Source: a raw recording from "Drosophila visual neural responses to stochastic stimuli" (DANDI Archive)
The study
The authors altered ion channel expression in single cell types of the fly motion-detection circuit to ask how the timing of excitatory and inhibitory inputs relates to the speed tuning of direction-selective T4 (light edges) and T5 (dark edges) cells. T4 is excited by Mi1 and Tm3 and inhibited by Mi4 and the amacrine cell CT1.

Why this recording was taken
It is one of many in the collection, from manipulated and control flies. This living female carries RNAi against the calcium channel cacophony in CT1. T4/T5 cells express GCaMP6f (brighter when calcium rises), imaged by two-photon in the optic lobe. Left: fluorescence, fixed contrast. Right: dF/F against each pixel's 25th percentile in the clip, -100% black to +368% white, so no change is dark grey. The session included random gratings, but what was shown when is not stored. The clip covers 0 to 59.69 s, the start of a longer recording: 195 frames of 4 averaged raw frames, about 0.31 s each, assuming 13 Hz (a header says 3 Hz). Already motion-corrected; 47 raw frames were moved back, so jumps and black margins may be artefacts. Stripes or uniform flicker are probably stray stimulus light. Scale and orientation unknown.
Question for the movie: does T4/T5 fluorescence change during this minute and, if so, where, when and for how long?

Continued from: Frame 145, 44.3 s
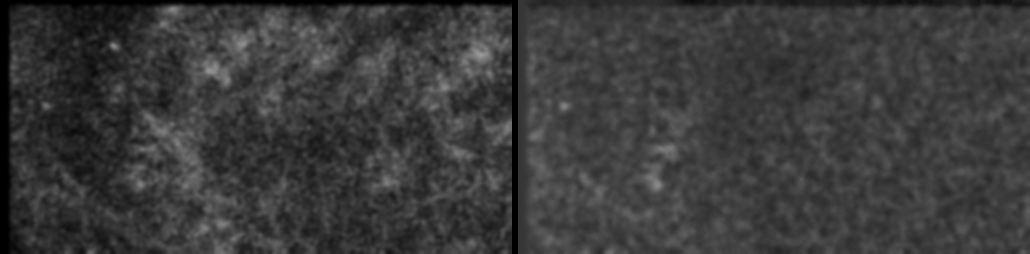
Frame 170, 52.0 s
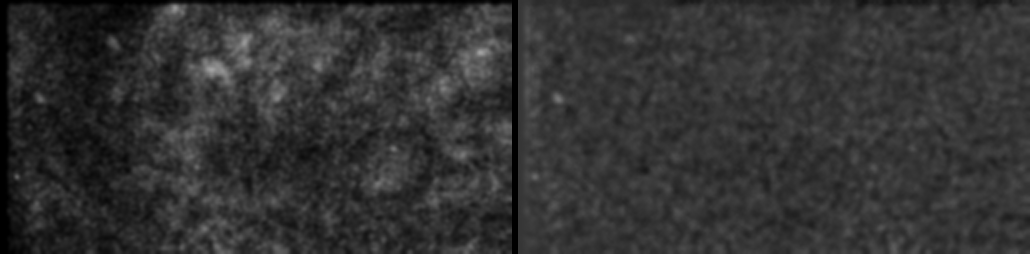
A second inward wave of T4/T5 excitation crosses the tissue, weaker than the one at 32.5-35 s. A few bright spots appear near the far field edge at about 45.0 s, a diffuse patch of far neuropil rises at 45.2-45.5 s, the activity moves toward the strip by 45.8 s and through it at 46.2-46.5 s, and the group beside the strip becomes intense at 46.8 s together with the long process. The order is that of the earlier inward wave, and in other flies T4/T5 activity also sweeps inward at about 45-48 s, so a stimulus moving in the same direction, probably another edge, is the likely cause.

The group beside the strip was already raised before the wave arrived. Its three neighbouring structures strengthen almost in place, dip briefly at 46.2 s, peak at about 300% dF/F, and fall to about 65% by 48.0 s and to rest by about 50.8 s. The long process fades with them, as expected if it carries calcium in the same or neighbouring cells, while the resting patches elsewhere do not change. The upper patch follows with a faint rise to about 35% around 47.7 s.

By 52.0 s T4/T5 are near baseline almost everywhere.

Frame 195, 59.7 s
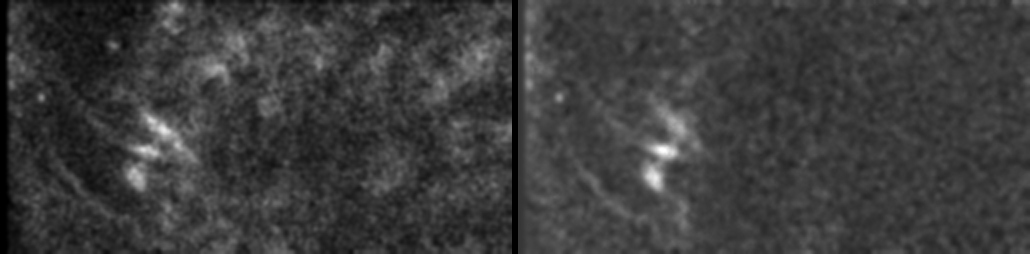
T4/T5 neurons stay near baseline for about six seconds, then activity begins again. From about 58.2 s dF/F creeps up by some 10-20% in the strip and around the long process. Then, in the last 0.3 s, three adjacent structures beside the strip jump from about 70% to 290%, while the far neuropil stays near baseline. They match the group that fired at 46.8 s in place and shape, and the long process and a finer strand appear with them. The resting patches on both sides keep their pattern and position, so the same T4/T5 processes are most likely being excited again rather than drifting back into focus.

Other flies in the collection also show T4/T5 activity rising at about 57-58.5 s, in several of them in much the same places as at 9-10 s, as if the stimulus sequence repeats after about 49 s. This group's sudden rise would then correspond to the opening of the first wave at 11 s, when the same place lit up.

Over the minute, T4/T5 fluorescence clearly changes: waves of excitation cross the tissue outward at 11-13.5 s and faintly at 24-25 s, and inward at 32.5-35 s and 45-47 s, with slower local responses between them. Their timing is shared between flies, so visual drive is probable. The clip ends before this last rise can decay, and nothing here can be tied to the CT1 knockdown.

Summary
T4 and T5 compute motion direction for light and dark edges. In T4, excitation from Mi1 and Tm3 is shaped by inhibition from Mi4 and CT1. Cacophony RNAi probably weakens CT1's GABA release, and GCaMP6f reports the resulting calcium in T4/T5.

T4/T5 were near baseline at first, apart from a sideways displacement at about 6.5-9 s. A central strip rose from 8.6 s. A strong wave of excitation then ran outward, from the long process and its neighbours at 11.1-11.7 s, through the strip at 12.0-12.3 s, to a far beaded band at 12.9-13.5 s. The far band recovered within a second, the strip over about ten. A faint outward wave at 24-25 s came with a four-second response of an upper patch. Inward waves ran from the far edge to the long process at 32.5-35 s and, more weakly, at 45-47 s. Five other flies, including three controls, show waves in the same directions at about the same times, so a shared stimulus, probably moving edges, is the likely cause.

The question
The movie answers this well. T4/T5 fluorescence clearly changes. The far band flares for about 0.6 s at each place near 13 s (13.2 s frame) and at 32.6-33.5 s. The strip is raised from 8.6 to about 22 s, peaking at 12.0-12.3 s, and again from 33.8 to about 38 s (34.5 s frame). The upper patch responds at about 24-30 s. The group beside the strip is raised at about 41-48 s and jumps at 59.7 s, as the clip ends.

Calcium is the best explanation for most of this. Resting patches across the field keep their pattern and place within about 3% of the field, except in the displaced or partly empty frames. Small local focus changes remain possible, mainly at the long process. The stimulus is inferred from shared timing, not recorded. No CT1 effect can be read from this fly.

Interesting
1. The inward wave at 32.9 s lights an upper row of far terminals that the outward wave at 13.2 s left dark, and four other flies show the same separation. The rows are probably lobula plate layers preferring opposite directions. Confidence is fairly high for separate rows, moderate for layers. A z-stack with a layer marker and logged moving edges would settle it.

2. Calcium in the strip and around the long process decays over 5-9 s after the first wave, but in the far band within a second. Drive may outlast the edge, or clearance may be slow. The difference is clear, its cause a guess. It is not clearly due to the RNAi, because two other RNAi flies recover sooner. Repeating one edge with long blanks, in several flies per genotype, would test this.

3. The same group beside the strip is raised at about 41-44 s, between waves, and fires at 46.8 and 59.7 s. It may have a distinct direction preference or receptive field. Confidence is high that it recurs, low on why. Mapping its receptive field with small moving bars would show what drives it.

